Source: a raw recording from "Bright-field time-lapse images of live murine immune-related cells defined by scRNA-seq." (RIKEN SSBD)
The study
The depositors filmed single live mouse cells, then isolated each with an automated cell picker and profiled it by single-cell RNA sequencing, which gave its type. One set covers three cell lines (T cell, leukemia, hematopoietic progenitor), apparently imaged as a mixture (inferred from the file name); the other covers primary blood CD4+ T, CD8+ T and B cells.

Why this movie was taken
It is one of many recordings pairing a cell's label-free appearance with its sequencing-defined type; it was not chosen for any event. This cell was assigned to the hematopoietic progenitor line. Greyscale transmitted light, one focal plane, Nikon Ti2-E, 20x objective; brightness is optical contrast and depends on focus, not a reporter. 30 frames, 1 min apart, 0 to 29 min, none dropped or averaged. The field is 32 x 32 µm, enlarged 4x from 100 x 100 px (0.08 µm per pixel as shown), with one fixed contrast. The crop appears re-centred on the cell in each frame, so travel cannot be read and surrounding objects may shift. Any other cell in view is of unknown type. No treatment or control is recorded; medium, temperature and substrate are unknown.

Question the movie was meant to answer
What do the shape, outline and internal texture of a single cell of this type look like over about half an hour, and do they change?

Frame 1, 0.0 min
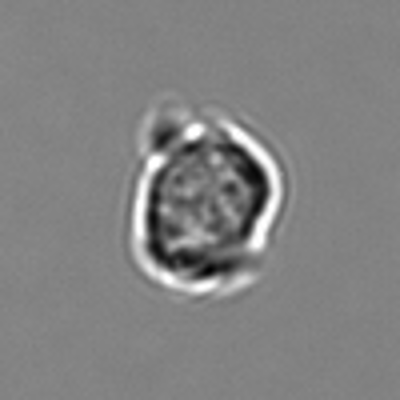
This is a single mouse hematopoietic progenitor-line cell, about 12 by 14 µm, the size expected of a proliferating blood precursor. In such cells a large nucleus typically fills most of the volume, leaving a thin cytoplasm with mitochondria and vesicles. Beneath the membrane, an actomyosin cortex holds the cell round under tension. Where the cortex weakens or detaches, internal pressure can push out a bleb; where actin polymerises against the membrane, it drives a ruffle or lamellipodium.

The cell is not a resting sphere now. Its outline is angular, and a small, faintly refracting lobe about 3 µm across protrudes at one end, where the bright rim is interrupted. The lobe's smooth, rounded form suits a bleb, though a ruffle or attached fragment is possible. Near the opposite end the rim breaks again beside a dark, streaked band, probably a membrane fold or second protrusion. The cell therefore seems to have a locally uneven cortex, perhaps a loose polarity. Its sharp edge and mottled interior suggest an intact cell, but without a label I cannot assign the spots to nucleus or organelles.

The coming half hour tests whether these protrusions turn over, which would indicate active cortical remodelling, or persist as fixed features.

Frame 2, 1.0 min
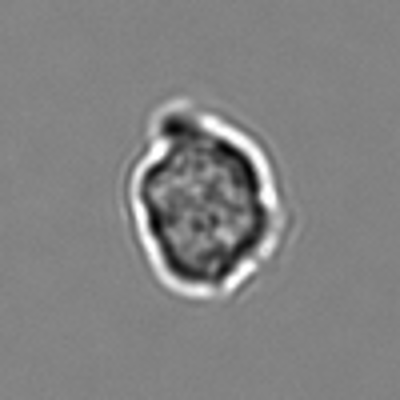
The cell is remodelling its cortex while on the move: within a minute one protrusion has gone, another has changed shape and a new weak spot has appeared, and the whole cell has shifted about 4 µm against the background texture, away from the lobe. The dark, streaked fold, which lay on the forward side, has disappeared and a nearly continuous edge has replaced it, so it was a transient ruffle or fold rather than a fixed feature. Just along the flank from there, the rim has become faint and broken over a shallow bulge, perhaps the same protrusion relocating or a new one starting.

The lobe, now at the rear, persists but is lower and opens broadly into the cell body, which makes an attached fragment less likely. It could be a bleb being drawn back as actin and myosin reassemble beneath its membrane, or a contractile rear knob. In other cells blebs inflate within tens of seconds (PMC9337749), so one-minute sampling probably misses steps. The interior mottling has also rearranged, so some of the change could come from the cell rolling or shifting through focus.

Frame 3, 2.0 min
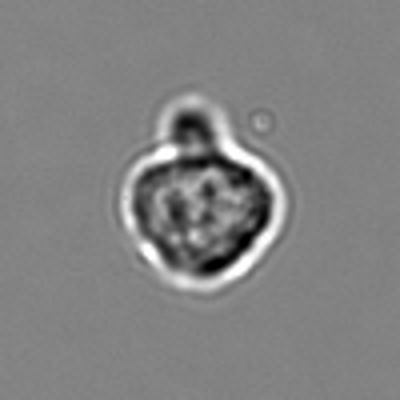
The cell is concentrating its protrusion at its rear pole: the lobe has grown into a blunt knob about 4 µm long with a constricted base, while the body has shortened along that axis and widened across it. This would fit cortical actomyosin squeezing the body and driving cytoplasm out through a weak spot, as in a large bleb. A dark band crosses the base and could be old cortex left behind there or the near edge of the nucleus.

My suggestion that the lobe was being drawn back now looks wrong, unless it retracted and a new one formed between frames. The cell has moved another 4 µm or so against the background, again directly away from the knob. That position favours a uropod, the contractile rear knob of polarised blood cells, over a leading bleb, although the medium could also be carrying the cell. Rotation into profile could exaggerate the knob's growth.

The flank bulge has gone and the rim there is continuous again, so that weak spot was short-lived. The small free particle nearby has no visible link to the cell, so I cannot call it shed.

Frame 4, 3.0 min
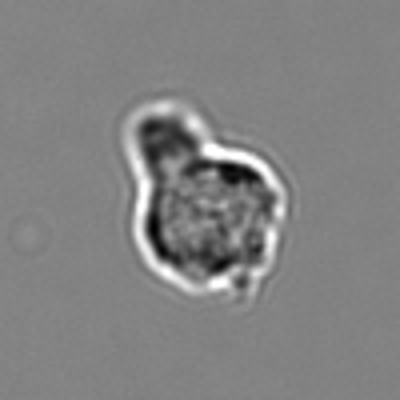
The progenitor is sustaining and enlarging its rear protrusion as it advances: the knob is now about 5 µm long, and its neck has widened, running smoothly into the body along one side while a sharp notch remains on the other. The dark band that crossed the base now reaches only partway, so cytoplasm probably flows freely into the knob. What remains of the band curves with the rounder body, which fits the edge of a nucleus left behind better than a scar of old cortex, though this is unproven.

The cell has moved a further 4 µm against the background, with the knob still behind. A lobe present for three minutes and always trailing makes a uropod more likely and a leading pseudopod unlikely, unless blebs are repeatedly renewed there between frames. Its tilt could be bending or whole-cell rotation.

Roughly opposite, on the side facing the direction of travel, the cell has put out a small, pointed projection, and the rim beside it has become ragged. This is probably fresh ruffling or a filopodium at the leading edge rather than a retracting tail.

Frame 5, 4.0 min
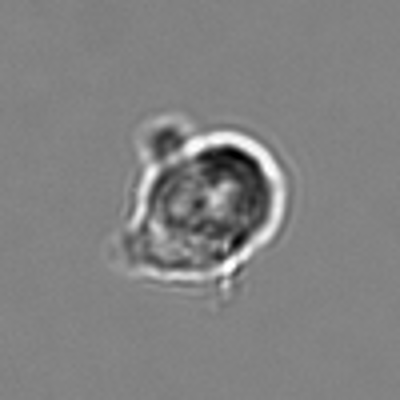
The progenitor is moving fast while it shrinks its rear knob and pushes out along one side: it has travelled about 13 µm against the background in the last minute, directly away from the knob. The knob has shrunk from about 5 to 3 µm, its neck has narrowed, and a bright edge now nearly closes off its base. Actomyosin at the rear probably squeezes cytoplasm back into the body, as when a moving blood cell retracts its uropod, though tilting out of focus could exaggerate the loss.

Along one flank, smooth a minute ago, the cell has extended a broad corner with a faint, open rim. Such a weak edge suggests thin membrane, so an actin-driven ruffle or lamella fits at least as well as a new bleb. Granular cytoplasm now fills the region behind it, while a rounder, smoother-bordered zone, possibly the nucleus, lies toward the opposite side. Because this corner lies to the side of the path, it is probably a side protrusion rather than the main front, though cell rotation could also have placed it there.

The small pointed projection remains as a thin stub, perhaps a retraction fibre or tether.

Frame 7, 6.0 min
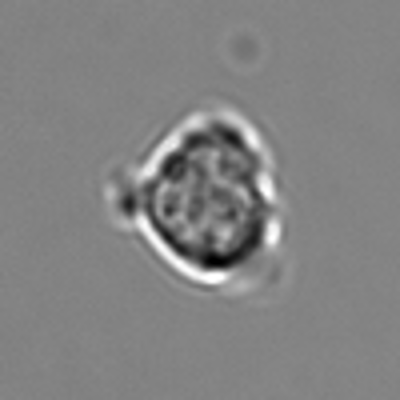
The progenitor first rounded up and then broke symmetry again while still advancing, so its cortex seems to alternate between tightening and local release. By 5 min, after moving about 14 µm, it had lost the broad flank corner and pointed stub, and a bright, continuous rim enclosed an oval body. Retraction within a minute fits actomyosin pulling in a ruffle or bleb and argues against a lasting leading edge on that flank.

By 6 min, about 5 µm further on, the body had become angular, about 12 to 14 µm across, and its rim had broken on the side roughly opposite the knob. A faint, organelle-poor veil about 4 µm wide now extends there. It lies toward the direction of travel, so a thin leading lamella is likelier than a chance bleb, though a pressure-driven front bleb is possible.

The knob persists at about 3 µm and still trails, which keeps a uropod likely. It has shifted around the outline as the cell's path curved, so the rear seems to swing in behind the new heading. Granular texture now fills the body, so the smooth zone I suggested as nucleus cannot be followed, perhaps because of rotation or focus.

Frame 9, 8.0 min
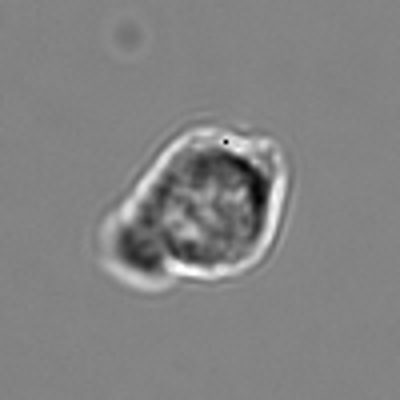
The progenitor has switched from rounding up to elongating along its path, with cytoplasm driven into the rear knob and a clear cap formed on the forward side. By 7 min it had withdrawn the thin veil and drawn its body into a compact, angular shape about 12 to 14 µm across, leaving only a low knob, and had moved just 3 µm. Within the next minute it advanced more than 6 µm and lengthened to about 17 µm, and the knob swelled to 5 to 6 µm wide, filled with granular cytoplasm through an open neck.

Renewed swelling of a shrunken knob suggests that actomyosin squeezes the cell repeatedly and the same rear site fills each time, so slow one-way retraction now looks unlikely. Because the knob keeps trailing, a uropod fits better than randomly placed blebs.

The forward cap has a bright, crinkled edge beyond a sharp dark arc, probably ruffled membrane outside the nucleus or organelle-rich interior, though a bleb is possible. Rotation may exaggerate this axis. The tiny black dot there is probably a clipped pixel, not an organelle.

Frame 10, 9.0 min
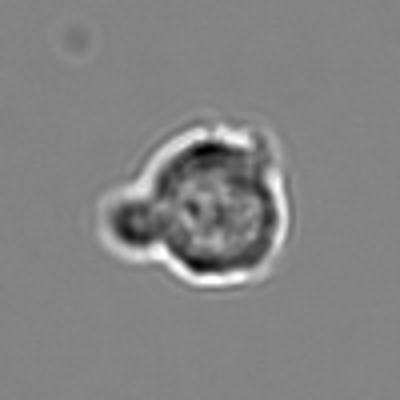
The progenitor is rounding its body again while keeping the knob, which now sits on a distinct neck. The cell has shortened only slightly, from about 17 to 16 µm, but the body is about a micrometre broader. The knob is narrower, about 4 to 5 µm across, with a notch on both sides where one flank previously ran straight into it. Actomyosin contracting around its base could produce this constriction, as in a uropod or a bleb with a firm neck. Grey cytoplasm still bridges the neck, so the knob is not pinched off.

At the forward pole, the clear cap has mostly collapsed. A narrow gap about 2 µm wide remains, with darker material reaching through it to a faint outer edge: probably a small bleb or ruffle starting, or the cap's remnant.

The knob has swung about 15 to 20° around the outline while this gap has barely moved, so simple in-plane turning of the whole cell does not explain the shift. The cell has moved about 4 µm, and the swing leaves the knob almost directly behind it. The rear is therefore probably bending or migrating into line with the path, as a uropod would, though rolling through focus remains possible.

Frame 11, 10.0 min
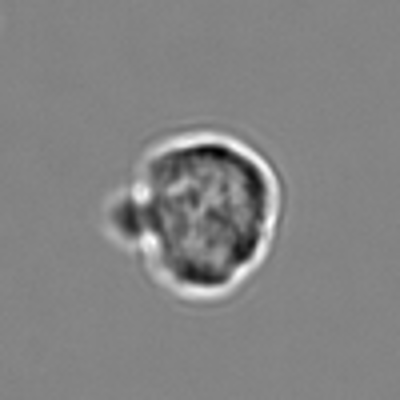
The progenitor is drawing the knob back into the body and sealing its other weak sites, so the cortex is again in a rounding phase, yet the cell has advanced about 8 µm in the minute with the knob behind. The knob has shortened from about 4.5 to 3 µm and lost its pale, granular centre, while the body has widened slightly across this axis to about 13 µm. Cytoplasm is probably flowing back as actomyosin contracts at the rear, although tilting out of focus could also shrink and blur the knob.

The neck is now marked by a bright notch on each side, with grey material still crossing between them, so a contractile collar may persist without cutting the knob off. The rim beside both notches is faint, perhaps because the surface there slopes or the cortex is weak.

At the forward pole, the gap has closed beneath a continuous edge, which fits a short-lived bleb or ruffle. This much travel without a visible front protrusion suggests that the front advances between frames or out of focus, or that the medium carries the cell along. The knob's base has hardly moved around the outline. A shallow dent with dark material behind it now marks the leading side, possibly local contraction.

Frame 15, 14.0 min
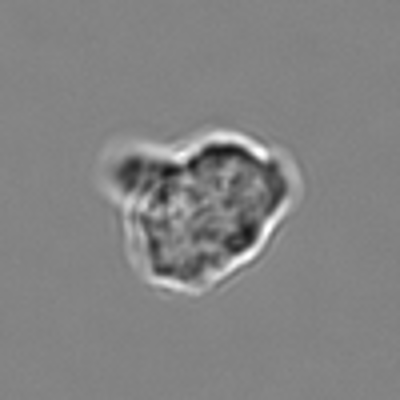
The progenitor did not finish drawing in its knob, as I suggested at 10 min, but re-expanded it while ruffling the opposite side and travelling nearly 40 µm in four minutes. By 11 min the smooth contour had given way to a ragged corner away from the knob, and by 12 min most of that far side was crinkled, suggesting actin-driven ruffles. The knob meanwhile became a broad-based cone, then by 13 min a round lobe about 5 µm across on a narrow neck, as if cytoplasm entered before its base tightened.

By 14 min the knob had partly merged with one flank, where fine parallel lines suggest membrane wrinkling as the neck opened or folded over. The ragged far edge has smoothed, leaving a faint cap, either a thin lamella or a bleb.

Throughout, the ruffled side faced forward and the knob trailed, so the cell probably has a protrusive front and a contractile rear with a uropod. Cultured human progenitors polarise this way, with actin at the leading edge and CD44 and moesin in the uropod (PMC2794375). The cell may also drift with the medium, and repeated blebbing at one rear site could mimic a uropod.

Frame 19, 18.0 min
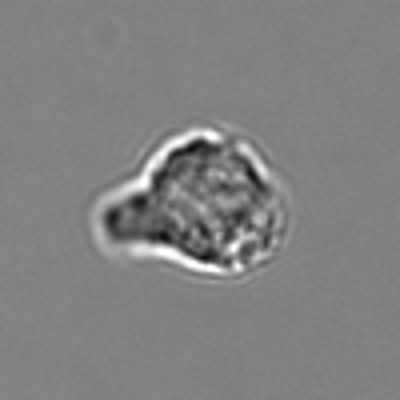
The progenitor has kept its front-rear axis through another round of tightening and release, travelling about 40 µm in four minutes with the knob at the rear and changing membrane at the front. By 15 to 16 min the body had rounded and the knob sat on a narrow neck, only about 3 to 4 µm across, with a bright edge nearly closing its base. By 18 min the neck had reopened and the knob tapered smoothly from the body, about 5 µm long and filled with grey cytoplasm. The narrowing therefore did not sever it, which fits a collar of actomyosin that tightens and relaxes.

The leading side went from ruffled to a smooth, pointed corner at 16 min, then to a folded margin with small ring-like structures by 18 min. These are probably ruffles closing on themselves, perhaps forming macropinosomes, though vesicles or small blebs are possible. A spike about 2 µm long beside this margin at 17 min was gone a minute later, probably a filopodium or retraction fibre.

A knob that trails persistently, with ruffles ahead, further favours a uropod, though no rear marker was imaged.

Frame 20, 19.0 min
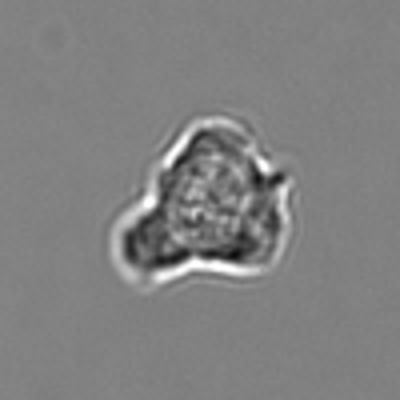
The progenitor has split its front into two lobes while keeping the knob at the rear, so its cortex now seems to tighten between several protruding sites. The knob remains, about 5 µm long and broad, but has swung roughly 15 to 20° while the ruffled side stayed put. The flank between them has turned from convex to indented, suggesting local actomyosin contraction that bends the cell, although rolling could contribute.

The folded margin has filled out into a smooth lobe, and its ring-like structures are no longer visible. Its ruffles probably unfolded or collapsed; I see no clear vesicle inside, so macropinosome formation remains unsupported. A sharp, dark notch separates this lobe from a new blunt one, whose faint rim and clear cap, about 2 µm deep, fit a bleb or thin lamella. The notch lies toward the direction of travel and the cell has slowed to about 4 µm in the minute, as might happen when two competing fronts pull apart.

A rounded, finely mottled zone about 7 by 8 µm now stands out centrally, plausibly the nucleus, with darker cytoplasm in the lobes. The rear pole I favoured at 18 min still trails; it is the front that has become divided.

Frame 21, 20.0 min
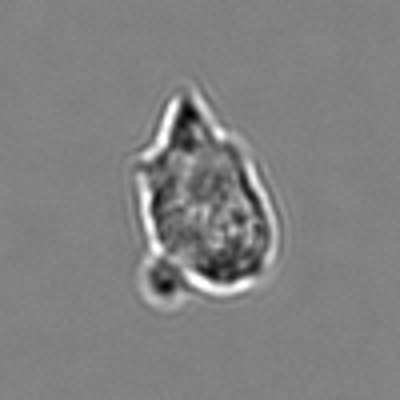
The progenitor has collapsed its three lobes into a teardrop while advancing about 9 µm, so local release of the cortex has given way to tightening along the flanks and one new pointed extension. The broad knob has probably shrunk to a ball about 3 µm across on a narrow neck, its cytoplasm squeezed back by actomyosin at the base; dim material still seems to bridge the neck, so I cannot call it shed. The indented flank now bulges and the sharp notch has gone, so both were transient, and the two other lobes are no longer separate.

Away from the knob, the blunt lobe formed a minute ago has become a cone about 4 to 5 µm long with straight, bright sides. It stands to one side of the last minute's path, so the cell may be extending a front in a new direction. The shape suits an actin-supported protrusion or a membrane stretched from an attachment better than a round bleb, though rolling could bring an existing ridge into profile. Coarse granules now gather in the blunt end. The central zone I suggested as nucleus is no longer distinct, so that assignment remains unproven.

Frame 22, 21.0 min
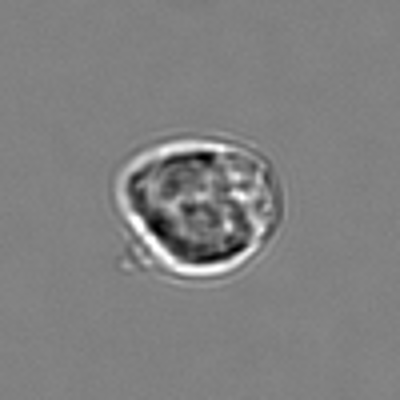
The progenitor has rounded up strongly, withdrawing both ends of the teardrop within a minute, while its cortex has given way along one side. It still advanced about 8 µm as its path turned toward the side where the cone had been. The body has shortened from about 17 to 13 µm and is about 11 µm across, which fits cortex-wide actomyosin tightening. The cone has gone, so it was a transient extension; if it was held by an attachment, that has let go.

For the first time the knob is absent, and a straight, unbroken rim runs where its neck seemed to be. Only faint specks and streaks about 2 to 3 µm across lie just outside, directly behind the moving cell. They could be residual membrane or tethers left by a retracting rear, shed fragments, or a knob tilted out of focus. Emptying the knob would be compatible with a uropod contracting as the cell moves, but a true loss would mean the rear is rebuilt rather than permanent.

On the forward side with the weak rim, a clear crescent about 1 µm deep lies beyond a crinkled, granular border. This is probably a shallow bleb lifting off the old cortex, though a thin lamella is possible.

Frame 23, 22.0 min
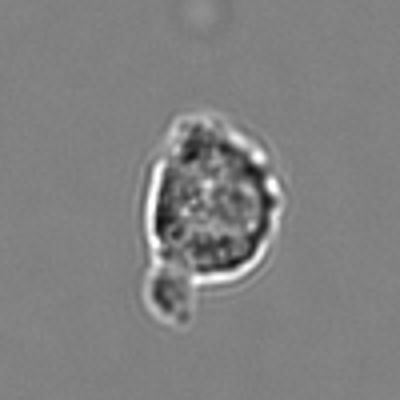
The progenitor has left its rounded state and regained two active ends: a knob about 4 by 5 µm behind and, roughly opposite, a ruffled cap about 4 µm wide facing its path, though it has slowed to less than 3 µm in the minute. Grey cytoplasm runs into the knob through an open neck, with one flank continuous and a notch on the other. Actomyosin squeezing the body could have refilled a collapsed knob within the minute, but the knob may also have tilted back into focus. The specks outside the rim at 21 min are gone and were probably part of it, so a recurring uropod at the rear looks likely, although a recurrent bleb remains possible.

The new cap has a faint, crinkled edge over dark, granular material, which fits actin-driven ruffling better than a smooth, clear bleb. Along the former weak side, the clear crescent has gone and the rim is mostly restored, as expected if cortex reassembled under a shallow bleb. Only a small point and short gaps in the rim remain there, perhaps a new ruffle or local weakness.

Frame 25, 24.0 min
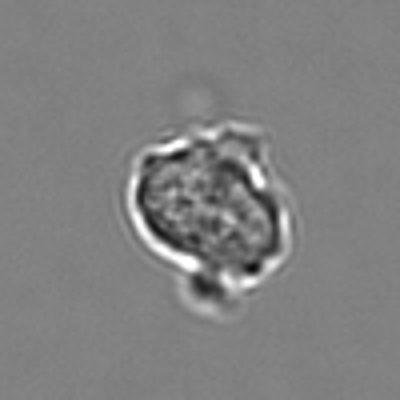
The progenitor ran through another squeeze-and-recoil cycle, filling the rear knob and then largely emptying it within two minutes as it advanced about 8 µm. By 23 min the cell was stretched to about 18 µm, and the knob had become a lobe about 6 µm wide, with one flank running straight into it and a deep cleft on the other. Granular cytoplasm reached the mouth of this wide neck, so actomyosin tightening at the cleft probably bent the cell and pushed contents toward the lobe. By 24 min the body had become an oval about 13 µm long, lying across the former axis. The knob is now about 3 to 4 µm across and blurred, so tilt may exaggerate its shrinkage. Dark material still spans its narrow neck.

At the leading end, the ruffled cap gave way to a flat edge with a spike about 2 µm long, probably a filopodium or a fold seen edge-on. A clear, angular flap then replaced the spike, overlying a dark arc. Its corners fit a thin lamella better than a round bleb. The front again leads and the knob trails, which favours a uropod, though emptying and refilling suits a recurrent bleb too.

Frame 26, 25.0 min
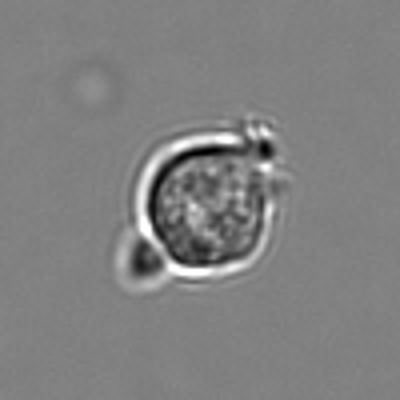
The progenitor has rounded its body again while making a sharp turn, and its cortex is now smooth almost everywhere except at two opposite poles. Within a minute the oval body has become nearly circular, about 11 µm across, with a strong, even rim that fits actomyosin tightening around the whole cell.

The clear flap has collapsed into a compact cluster about 2 to 3 µm across, with a dark spot flanked by bright ones and a faint wisp beside it. This is probably lamella folded into ruffles or small blebs; a vesicle is possible, but none is resolved. The rim is still broken there, so this patch has not sealed.

The knob has persisted at 4 to 5 µm, but a bright edge now runs across its base and no cytoplasmic bridge is visible. A tight collar could do this, as could a neck out of focus, since the knob itself is blurred; earlier narrowings reopened, so severing is unproven. The cell moved about 8 µm, roughly at right angles to its previous path. The knob swung about 45° toward the new rear while the ruffled site moved much less. That fits a mobile uropod swinging in behind a turn, though rolling could contribute.

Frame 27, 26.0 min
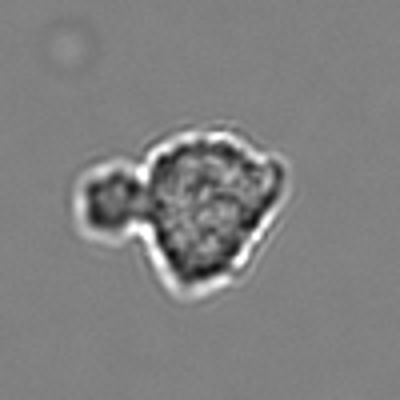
The progenitor has lost its rounded shape and reopened the passage into its knob, so the tightening at 25 min was another brief phase. Grey cytoplasm again crosses a neck about 2 µm wide between two bright notches. The missing bridge at 25 min therefore reflected a tight collar or a neck out of focus, not severing. The knob is about 5 µm across and more sharply focused, so part of its apparent change is probably tilt. It has swung about 45° around the outline, in the same sense as the cell's turn, while the ruffled site moved much less. This again fits a mobile or bending rear that lags behind the heading, although rolling could contribute. The cell has slowed to about 4 µm in the minute.

The ruffled cluster has given way to a blunt corner with a thin, faint rim, probably a ruffle unfolding into a small lamella or a bleb filling. Between the poles, the flanks have straightened to meet at a new corner, which suggests uneven cortical tension. A dark arc inside the body could be part of a nuclear edge or a surface fold; one frame cannot distinguish these.

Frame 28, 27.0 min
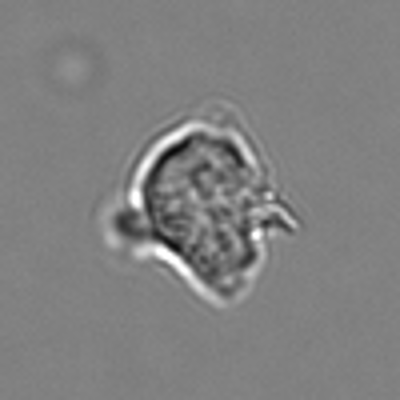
The progenitor is emptying its knob again while the ruffled pole throws out a thin, hooked projection, so the two ends are still active together, yet the cell has almost stopped travelling, moving less than 2 µm in the minute. Surface activity alone therefore does not propel it; it may have lost grip or be changing direction. The knob has shrunk from about 5 to 3 µm and blurred, and grey material still joins it to the body. Cytoplasm has probably flowed back, although tilt could exaggerate the loss. Fine curved lines inside its base may be membrane wrinkling as it draws in. The knob has moved only about 15 to 20° around the outline, less than in its last two swings.

Opposite, the small corner has become a bent process about 4 µm long beyond a broken, bright-spotted rim. Its thin, folded look fits an actin-driven ruffle seen edge-on better than a pressure-filled bleb, though a membrane tether is possible. The body has lengthened to about 15 µm across the knob axis, with a clear pocket at one corner and a faint shallow bulge at the other end, probably small blebs or lamellae. The internal arc seen at 26 min is gone, which favours a surface fold over a nuclear edge, unless rotation hid it.

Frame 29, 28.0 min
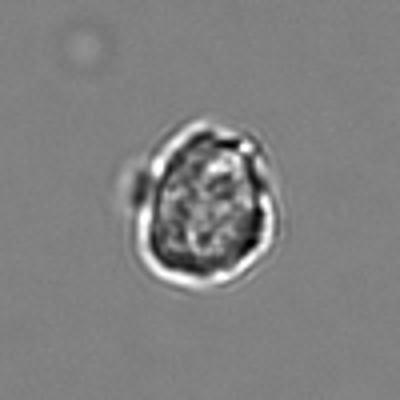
The progenitor has tightened into another rounded phase, taking in most of its protrusions within a minute and still hardly travelling, at about 2 µm. The body has shortened from about 15 to 13 µm and is about 11 to 12 µm across. The hooked process, the clear corner pocket and the faint bulge opposite it have all gone, and a strong rim encloses most of the cell. Such fast, complete withdrawal fits cortical actomyosin reeling in a ruffle, and makes a fixed tether less likely.

The knob has flattened to a blurred cap about 2 µm deep. The rim stays open at its base, so this site is reduced rather than sealed. A second gap, with a bright bead and dark edge segments, lies on the shoulder near the former hook, probably folded membrane or a new ruffle starting. The knob and this gap lie closer together than the knob and hook did, which in-plane turning alone cannot explain. With both poles reduced and travel stalled, the cell may have partly relaxed its front-rear polarity.

Inside, a coarsely mottled zone is set off from a darker margin. It could be the nucleus, but rounding may simply have changed the focal section.

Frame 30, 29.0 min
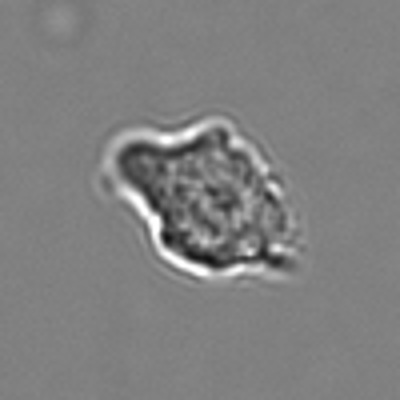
The progenitor ends the recording by breaking out of its rounded phase, stretching within a minute from about 13 to 17 or 18 µm and reopening both poles. At the knob pole it has extended a broad lobe about 5 µm wide, filled with grey cytoplasm and enclosed by a continuous rim. Actomyosin tightening along the indented flanks could have driven contents there. A dim speck about 1 µm across outside its tip may be what is left of the flattened knob, carried outward or out of focus, so the lobe may be new rather than the knob refilled.

Opposite, the rim has become ragged and faint over granular cytoplasm, with a spike about 2 to 3 µm long beside it, which fits renewed actin ruffling with a filopodium or retraction fibre. The cell has moved about 3 µm toward this ragged side, so front and rear are again aligned with travel. The mottled zone no longer has a darker margin, so its identity as nucleus stays unproven.

Over 29 minutes this cell repeatedly rounded and elongated, and for most of that time the knob trailed while ruffled or folded membrane faced forward. That supports a front-rear polarity with a uropod, although refilling by blebs at the rear, and some drift with the medium, cannot be excluded.

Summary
This progenitor-line cell stayed active throughout, alternating between rounding and uneven protrusion while it travelled roughly 200 µm along its path. The crop follows the cell, but the background texture, and free particles resting in it, shift past it and reveal its motion. It moved about 4 µm per minute at first, about 9 on average from 3 to 20 min, and only 2 to 4 from 25 min on. In other blood cells, an actomyosin cortex under tension rounds the body and squeezes the rear, while actin polymerisation drives ruffles and lamellae in front. That machinery probably works here, but it was not labelled.

At 0 min the cell was angular with a small lobe. The lobe became a knob of 3 to 6 µm, enlarging by 3 min, shrinking at 4 min and swelling again at 8 min. To about 20 min the knob trailed almost directly behind, and its neck narrowed and reopened, while ruffles, veils and folded edges usually faced forward. The front split into two lobes at 19 min, then collapsed to a teardrop at 20 min. The cell rounded at 21 min with no visible knob, but one was back at 22 min. As the path turned at 24 to 26 min, the knob swung round in the same sense. The cell nearly stalled at 26 to 28 min, and by 29 min had stretched to about 18 µm, with a broad lobe opposite a ragged, spiked edge.

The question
The movie answers the question clearly for outline and only partly for internal texture. The cell changed shape nearly every minute, its body about 11 to 13 µm across when rounded (21, 25 and 28 min) and the whole cell about 17 to 18 µm when extended (8, 20, 23 and 29 min). Its edge varied from strong and continuous to broken over veils, blebs or ruffles (6, 18, 24 and 29 min). The interior stayed granular and kept rearranging, but rolling and one focal plane confound this, and no nucleus could be followed. Of three other recordings of the same line, two show a travelling cell with a trailing knob and one a mostly round cell. One T-line cell stayed round and in place, whereas one leukemia-line cell crept along with a narrow tail. The behaviour therefore recurs in this line but is not universal, and so few cells cannot show that it separates the types.

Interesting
1. The knob was at the rear for most of the recording, often opposite ruffles. This is probably a uropod: cultured human progenitors carry CD44 and moesin in the uropod and actin at the front (PMC2794375). Repeated rear blebbing is an alternative, and T cells with disrupted microtubules form only transient uropod-like protrusions (PMC2808253); the 29 min lobe may be new. I am fairly confident that the knob trails, moderately that it is a uropod, and cannot exclude some drift with the medium. Actin, myosin and CD44 or ERM labels, with ROCK inhibition and fixed fiducial beads, would test it.

2. The body drew in at about 5, 10, 15, 21, 25 and 28 min, perhaps reflecting pulsed cortical contractility; at 25 min the knob stayed out. My confidence is low: the intervals are irregular and rolling could contribute. Fast 3D imaging with a RhoA or myosin reporter, with and without blebbistatin, would test it.

3. Ring-like structures in the leading, folded margin at 18 min were gone at 19 min, possibly closing ruffles. Macropinocytosis is a guess, with very low confidence because no internal vesicle was resolved. Fluorescent dextran uptake imaged alongside a membrane dye would test it.

